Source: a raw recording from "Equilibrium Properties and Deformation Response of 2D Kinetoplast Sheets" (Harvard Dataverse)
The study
The authors film single purified kinetoplasts from the trypanosomatid Crithidia fasciculata in microchannels 2 µm deep. A kinetoplast is a sheet of thousands of interlocked mitochondrial DNA rings. The sample is cell-free, in buffer. The collection has ten recordings at equilibrium with no field and this one under an electric field, to study the sheet's equilibrium properties and its response to deformation.

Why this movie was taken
It is the recording in which a field drives one kinetoplast through a hyperbolic funnel into a constriction 3.8 µm wide. Grey is fluorescence of the DNA dye YOYO-1 (63x/1.4 oil objective). The channel walls are unlabelled and invisible; the funnel is inferred to be on the right and the narrow channel on the left. The exact entrance position, the voltage, its on/off times and the temperature are unknown. There are 319 frames, 0.0328 s apart, from 0 to 10.43 s, each the mean of two raw frames (61 frames/s by the depositors' rate; no timestamps in the file). Scale 0.0865 µm per pixel after 2x enlargement; field 86.3 x 7.1 µm. Lightly smoothed, one fixed contrast, no registration or bleach correction.

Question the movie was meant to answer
How do the position, shape, size and brightness distribution of the kinetoplast behave over the recording, and when and where does any change occur?

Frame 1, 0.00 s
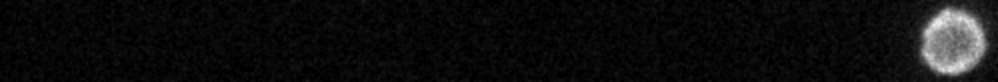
The object is one kinetoplast, the mitochondrial genome of *Crithidia fasciculata*, stripped of its cell and proteins. From other work, it comprises about 5,000 minicircles of roughly 2.5 kb, each linked to about three neighbours, and a few dozen maxicircles. In the living parasite, maxicircles encode mitochondrial genes, minicircles mostly encode guide RNAs for editing their transcripts, and proteins pack the network into a disc about 1 µm across. Freed in buffer, the rings swell by entropy and charge repulsion, yet their links hold them together as a soft, sheet-like membrane that is often cupped in free solution.

The experiment asks how this sheet deforms when the field pulls its negatively charged DNA through a gap narrower than itself, and whether its links restore its shape.

At the start the sheet looks relaxed: it is nearly circular and about 5.6 µm across, so it must fold, compress or stretch to enter 3.8 µm. YOYO-1 reports more DNA per area along the rim than in the centre, consistent with the densely linked border known in kinetoplasts, though an upturned edge could add to it. The sheet sits at the inferred funnel side, with no detectable DNA in the channel ahead. One frame cannot show whether the field is already acting.

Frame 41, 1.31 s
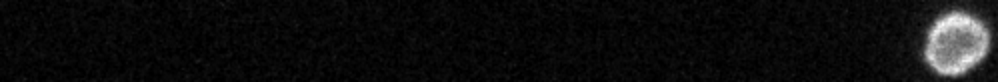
The kinetoplast is still close to its resting shape, and nothing yet shows it being pulled into the constriction. It drifts about 0.7 µm away from the narrow channel until roughly 0.66 s, then comes about halfway back. Thermal motion alone probably does not explain this: two other kinetoplasts filmed without a field moved about 0.15 µm along either axis in the same time, and never more than 0.5 µm. Weak residual flow is the likelier cause, though a small leftover field is possible. A field strong enough to drive the sheet should move it persistently toward the channel.

The outline goes from nearly round to slightly oval, with one flank intermittently flattened. The long axis lies about 45° to the channel, whereas funnel stretching should align it with the channel. Thermal bending and shearing of a soft membrane is therefore the likelier cause, though slight rotation or tilt of a cupped sheet would look similar.

The rim stays DNA-rich all the way round while bright patches along it shift. Probably rings jiggle and small folds come and go, with the border's links intact.

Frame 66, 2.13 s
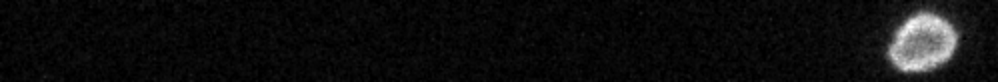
The kinetoplast is now being driven toward the constriction, most likely because the field has come on. Until 1.87 s it creeps only about 0.5 µm that way, then moves roughly 1.1 µm and 1.3 µm in the next two 0.13 s steps, reaching about 10 µm/s. So abrupt and persistent a start is far beyond the earlier wander. The pull probably acts on the phosphate charges of every ring, carrying the linked network along as one body; a sudden flow could move it similarly.

The sheet turns and deforms modestly as it starts. Along the channel it gains 0.3-0.4 µm, and across it loses about as much. Roughly half of this comes from the oblique oval swinging toward the channel, from about 45° to 26°. The rest is a small true stretch, since its own long axis grows only from about 5.8 to 6.0 µm while the short axis shrinks from 5.1 to 4.8 µm. A narrowing funnel that pulls the leading side harder would do both, though the oval shape and flattened flank predate the motion. The DNA-rich rim remains continuous, with no sign of torn links.

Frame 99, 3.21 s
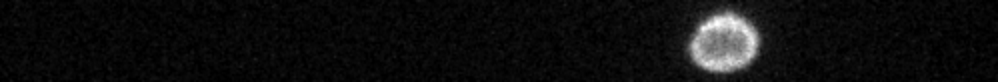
The kinetoplast is accelerating toward the constriction as an intact sheet, covering about 17 µm while its speed rises from roughly 11 to 20 µm/s. Drag balances the electric pull almost instantly at this scale, so the rising speed means a growing driving force. Probably the sheet is moving into stronger field as the funnel narrows, although a voltage that rises over time could do the same.

The sheet keeps the slight lengthening it gained at the start but is drawn out no further: it stays about 6 µm long and 5.2 µm wide while its long axis continues turning toward the channel, from about 26° to 16°. If the speed gradient is spatial, a sheet deforming freely with the field would nearly double in length over this distance. Either the linked rings share the tension and recoil about as fast as it builds, or the rise is a change of voltage that pulls front and rear alike.

The leading end stays narrower than the rear. The rim remains DNA-rich and continuous, and no fragments trail behind. The sheet is still wider than 3.8 µm, so it is not yet squeezed into the constriction.

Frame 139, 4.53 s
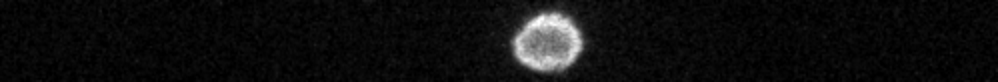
The kinetoplast is still being driven toward the constriction, but the pull on its DNA has abruptly weakened. Its speed falls from about 20 to 9 µm/s within roughly 0.15 s, around 3.3 s, then recovers to 11-12 µm/s by about 3.9 s and stays there. A narrowing funnel should speed it up, and so sharp a drop over less than half a body length points to a lower voltage; wall friction or opposing flow is less likely. If the voltage changes in mid-run, the earlier acceleration may also have been partly a voltage change, which weakens the idea that the links were resisting a strong front-to-rear pull. The later steady speed suggests a nearly uniform field here, which moves every ring equally and barely stretches the network.

The sheet stays about 6 µm long and 5.1 µm wide although the pull has halved, so little of its shape depends on the instantaneous force. Its front, narrow since the drive began, becomes blunter on average, while one flank beside it stays flattened and oblique. That fits a slowly relaxing bend in the soft rim better than stretching. The DNA-rich border remains continuous, and the sheet has not been squeezed to 3.8 µm.

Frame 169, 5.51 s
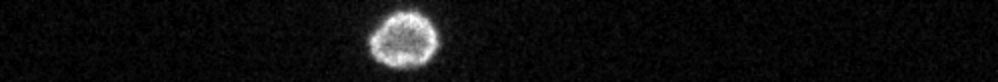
The kinetoplast is still being pulled toward the constriction as one linked sheet, and it narrows slightly as it goes. It travels about 12 µm, its speed creeping up from about 11.5 to 14 µm/s before falling to about 6 µm/s in the last 0.1 s. If the creep came from a tightening funnel, a sheet deforming freely with the field would lengthen by roughly 15-20%, or about 1 µm. Its length does not change, near 6 µm, while its width falls gradually by about 0.15 µm to 5.0 µm and it shifts about 0.2 µm to one side. The funnel walls or the field may be starting to crowd one flank, but the links keep the network from following any speed gradient fully. The final slowing runs against funnel acceleration and is abrupt, so another voltage drop is likeliest, though wall drag could add to it.

The front keeps a blunt point and one flattened oblique flank through most of the interval. In recordings of other kinetoplasts without a field, corners and bulges of the border last for tens of seconds, so an uneven border or lasting fold is likelier than fast thermal flicker. The rim stays DNA-rich and continuous, and at 5 µm the sheet is not yet in the 3.8 µm gap.

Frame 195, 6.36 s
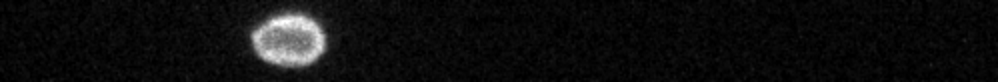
The kinetoplast partly recoils while the pull is weak, then is pulled hard again and squeezed into its clearest elongation so far. It creeps at a steady 6 µm/s until about 5.9 s, then jumps to 17-18 µm/s within roughly 0.15 s. So abrupt a change over so short a distance points to a voltage step rather than a smoothly narrowing funnel, though release from wall drag is possible.

In the slow phase the sheet shortens by about 0.2 µm and widens by 0.1-0.2 µm over some 0.4 s, a sign that the links and border restore a rounder shape in a few tenths of a second. By 6.36 s it has reached about 6.5 by 4.7 µm, and its long axis lies along the channel. The speed stays flat while this happens, so there is little sign of the front being pulled faster than the rear. Converging side walls pressing on the flanks therefore explain the elongation better than field-gradient stretching, although rotation, tilt or wall drag hiding a gradient could contribute.

The oblique flank gives way to a more symmetrical front. Because its projected area barely changes so far, the network probably deforms by shear and reorientation of its rings. The DNA-rich rim stays unbroken.

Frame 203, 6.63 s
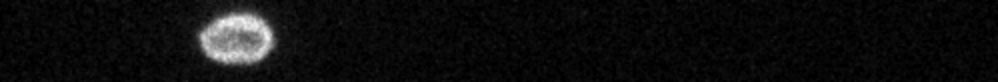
The kinetoplast is still being pulled toward the constriction and is now compressed from the sides rather than drawn out. It travels about 4.5 µm at a steady 17-18 µm/s, slowing to about 15 µm/s in the last step. Its length holds at about 6.5 µm while its width falls by another 0.2 µm, to about 4.5 µm, so its projected area drops by about 4%. Up to 6.36 s narrowing was paid for by lengthening; now the rings must pack more closely or the flanks must tilt or fold.

A steady speed gives little sign of the front being pulled faster than the rear, which again favours side walls pressing on the flanks over field-gradient stretching. A voltage falling as the funnel narrows could still mask a gradient.

The DNA-poor centre is becoming a narrower band between the flanks, consistent with their leaning or folding inward. The border remains continuous and sheds no DNA.

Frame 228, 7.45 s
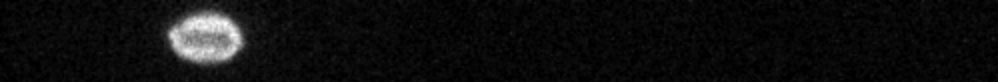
The kinetoplast stops almost completely and then is pulled onward, yet stays elongated while no longer being driven at speed. It falls from about 17 µm/s to near rest within roughly 0.15 s, creeps only 0.1-0.2 µm between 6.76 and 7.18 s, then speeds up to 9-10 µm/s by 7.45 s. A voltage drop and return is the simplest cause. Jamming against the funnel walls is also possible, but a jammed sheet should narrow further before moving, and its width hardly changes.

Through the stall it remains about 6.4 µm long and 4.4 µm wide, whereas it began to round up within about 0.4 s in the slow phase before 5.94 s. This favours side walls now holding the flanks, although a slower recoil from the larger strain or a tilted sheet is not excluded.

The DNA itself is redistributed. As the projected area falls a further 5%, the centre becomes about 10% brighter and the bright flanks thicken inward, while the total DNA signal changes little. The same rings are therefore packed or folded into less area, although blur from the closer flanks adds some light to the centre.

Both ends are blunt points; the rear gains its corner around 6.76 s and keeps it, probably a lasting bend in the rim. The DNA-rich border stays closed.

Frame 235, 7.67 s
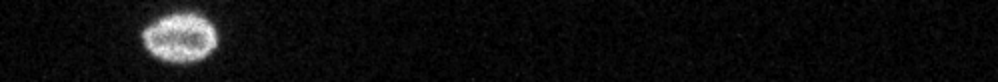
The kinetoplast is carried toward, or possibly already into, the constriction at a steady 9-10 µm/s. The acceleration that ended the stall has levelled off, so the electric pull on its DNA is probably nearly constant over these 2.2 µm.

The sheet stays about 6.4 µm long and 4.4-4.5 µm wide, the shape it had while almost stationary. The present pull therefore does not seem to set its elongation. Walls that kept narrowing should squeeze it further, so it is either in a nearly parallel stretch or still holding slowly relaxing strain. Optical blur can widen the outline by several tenths of a micrometre, so the measured width alone cannot place it outside the 3.8 µm gap. Its flanks remain curved, however, rather than flattened along parallel walls.

The pointed front keeps a slight dent on one side, probably a bend in the rim. The DNA-rich border remains continuous, with no DNA trailing behind.

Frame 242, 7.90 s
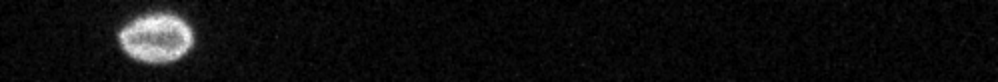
The kinetoplast is still being carried toward, or along, the constriction at about 9 µm/s, with no lasting change in shape. It covers roughly 2.1 µm here, making about 4.3 µm at nearly constant speed, and stays about 6.5 µm long and 4.4 µm wide. At fixed voltage the field strengthens as a channel narrows, so constant speed together with constant width favours a nearly uniform stretch of channel over a still-tightening funnel. A slowly falling voltage could hide some narrowing. The retained elongation still fits either holding by the side walls or slowly relaxing strain.

The trailing rim keeps its corner on average, and the front its point. Apparent sharpening and blunting from frame to frame is no larger than measurement noise, so it is not evidence of thermal flexing. In other kinetoplasts filmed without a field, border corners last for tens of seconds; a lasting bend or uneven border is therefore the likelier origin here too. The DNA-rich rim stays closed throughout, and no DNA trails behind, so there is no sign that links are breaking.

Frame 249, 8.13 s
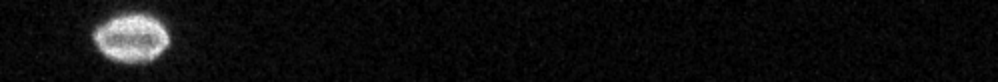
The kinetoplast is still being carried at about 9 µm/s, and its shape has reached a near-steady state. It moves another 2.1 µm, so it has now travelled about one body length at nearly constant speed while staying about 6.5 µm long and 4.4 µm wide. This strengthens the case for a nearly uniform stretch of channel, because a tightening passage should have squeezed it over that distance. Elongation has also lasted about 1.8 s, whereas the sheet began to round up within roughly 0.4 s in the slow phase before 5.94 s. That earlier change was only a few tenths of a micrometre, so slow relaxation of the larger strain remains possible. However, both flanks have kept to fixed lines, within a few hundredths of a micrometre, since the stall began. Confinement by the side walls is therefore more likely than leftover strain, although the flanks remain curved rather than pressed flat.

Both ends stay pointed. The DNA-poor centre remains a band along the channel, probably because the flanks lean or fold inward. The DNA-rich border stays closed, with no DNA shed.

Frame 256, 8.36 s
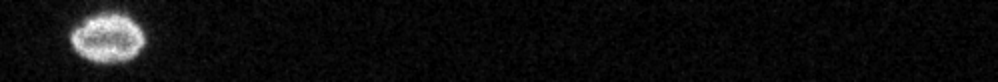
The kinetoplast is still being carried steadily, with no measurable change in its overall deformation. It moves about 2.0 µm at roughly 9 µm/s, easing to about 8 µm/s in the last step, at the edge of measurement error, and stays about 6.5 µm long and 4.4 µm wide. This balance of electric pull and drag has now held for about 8 µm, which again fits a nearly uniform stretch of channel better than a tightening funnel.

The trailing rim keeps its small point and the front its slight dent, so both look like lasting bends in the soft border rather than passing ones. The DNA-rich rim stays closed and leaves no DNA behind, so its links appear to hold.

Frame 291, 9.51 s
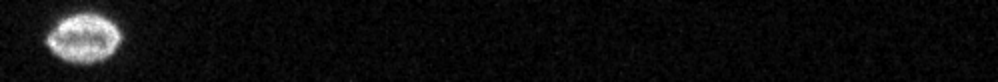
The kinetoplast has stalled for a second time, then starts to be driven again, and its elongation survives almost a second with very little pull. Its speed drops from about 9 µm/s to roughly 0.6 µm/s within about 0.1 s, near 8.4 s, and stays there. It covers only about 0.9 µm by 9.31 s, then another 1.2 µm by 9.51 s as the speed climbs over some 0.25 s. As before, a voltage cut and return is the simplest cause. Jamming is less likely because the sheet does not narrow before restarting, and the residual creep could be weak flow.

Throughout, the sheet stays about 6.5 µm long and 4.3-4.4 µm wide, with no detectable recoil toward its earlier rounder shape. It also hardly wanders sideways during the stall, by about 0.01 µm, whereas two other kinetoplasts filmed without a field typically wandered 0.08 µm in about a second. This shifts the balance clearly toward side walls holding the flanks, although a tilted or folded sheet is not excluded.

Both ends stay pointed. The DNA-rich rim stays closed around the DNA-poor central band and sheds no DNA, so the links appear to hold.

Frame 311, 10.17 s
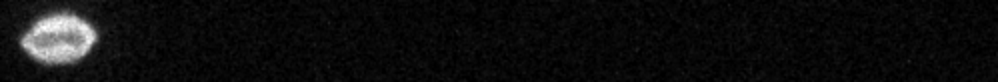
The pull on the kinetoplast resumes only briefly before failing a third time. The sheet moves at about 9 µm/s until 9.61 s, averages 5-6 µm/s as it slows to 9.74 s, then advances under 0.2 µm by 9.94 s. It finally creeps on at roughly 2 µm/s, for a total of about 2.2 µm. This repeated stopping at different places, without further narrowing, favours a voltage being switched or turned down over repeated jamming. Sticking to a wall should pin part of the rim while the rest stretches, yet both ends slow together; weak residual flow could add to the late creep.

The sheet stays about 6.5 µm long and 4.3 µm wide through driving and stall alike, so its shape again does not follow the instantaneous pull. Side walls holding the flanks remain likeliest; allowing for blur, the width could even fit the 3.8 µm channel, though the flanks stay curved.

Both ends remain pointed throughout. The DNA-rich rim stays closed and sheds no DNA.

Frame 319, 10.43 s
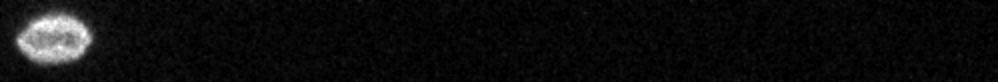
The kinetoplast ends the recording still creeping along the channel, under only a weak pull or weak flow, with its deformation intact. It advances about 0.4-0.5 µm, roughly 1.7 µm/s and a continuation of the preceding creep, with no clear advance in the last step. It stays about 6.5 µm long and 4.3-4.4 µm wide, so neither further squeezing nor recoil is detectable.

Over the whole movie, the shape changed in two steps. A first, smaller lengthening and narrowing came with the start of the drive near 2 s, about half of it the oval turning into line. The larger change came between about 5.9 and 6.8 s, and the sheet then held it through repeated driving and stalling. Since then its centre has wandered sideways only about 0.1 µm, whereas two kinetoplasts filmed without a field wandered at least 0.2 µm, usually 0.5-0.6 µm, over as long. Confinement by side walls is therefore the likeliest explanation, although the walls are not seen.

The DNA-rich rim is still closed, no fragments were seen and the total DNA signal has fallen by only about 4%, so the links probably deformed without large-scale breakage. Because the sheet is never seen leaving the confinement, the movie cannot show whether its original shape would return.

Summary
The kinetoplast is thousands of linked DNA rings that move and deform as one soft sheet. An electric field probably pulls on phosphates throughout the network, drag sets its speed, and the links and border resist distortion.

Until about 1.9 s the sheet drifted and flexed, nearly round at 5.6 µm. It was then driven toward the constriction and lengthened slightly, about half of this by its oblique oval turning into line. It reached about 20 µm/s by 3.2 s, dropped abruptly to 9 µm/s and recovered to 11-14 µm/s, staying roughly 6 by 5.0-5.2 µm. It slowed to 6 µm/s at 5.5-5.9 s and partly rounded up, then ran at 17-18 µm/s and became about 6.5 by 4.4 µm by 6.8 s. It kept this shape through stalls near 6.8-7.2, 8.4-9.3 and 9.7-9.9 s and the drives between them.

The voltage probably varied in steps, but it was not recorded. Side walls probably hold the elongated shape, though slow recoil is possible. The DNA-rich border stayed closed and shed no visible fragments.

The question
The movie answers this partly. Position is clear: the kinetoplast travels about 78 µm, nearly all after 1.9 s, in bursts separated by stalls. The 0.00 and 4.53 s frames show a round, then slightly oval sheet; 7.45, 8.13 and 10.43 s show lasting elongation, which arose about two-thirds of the way along its path. From 0.00 to 10.43 s, length rises about 15% and width falls about 25%. Projected area falls 12% from its average before the drive, mostly after 6.4 s. Total YOYO-1 signal falls only about 4%, mostly as the sheet narrows, so bleaching or DNA loss is minor. YOYO-1 stays rim-rich, but the DNA-poor centre becomes a band about 15-25% brighter than at rest. Invisible walls leave the exact entry point unresolved; full recovery is not seen.

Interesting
First, elongation persists through almost a second of weak pull (8.4-9.3 s), although the sheet partly rounded within 0.4 s at 5.5-5.9 s. After 6.7 s it also wanders sideways only about 0.1 µm, less than two field-free kinetoplasts did over as long (usually 0.5-0.6 µm). I am fairly confident in wall confinement. Labelling the walls, recording the voltage and filming the sheet after it exits would test it.

Second, the DNA-poor centre narrows to a band while the bright flanks thicken inward (0.00 versus 8.13 s). With nearly constant total signal in less area, the same DNA is more crowded in projection. The flanks may fold inward, or the rings may pack closer together; blur adds to the brighter centre. Three-dimensional imaging could distinguish these.

Third, both ends become pointed, the front with the drive and the rear from about 6.8 s, and both stay so to the end. Faster sharpening and blunting is within measurement noise. Corners in field-free kinetoplasts also last for tens of seconds, so these may mark folds or uneven linking in the border, but this is tentative because tilt looks similar. Tracking corners over repeated passages, then after cutting selected rings with restriction enzymes, would test whether they recur at fixed sites and depend on linkage.

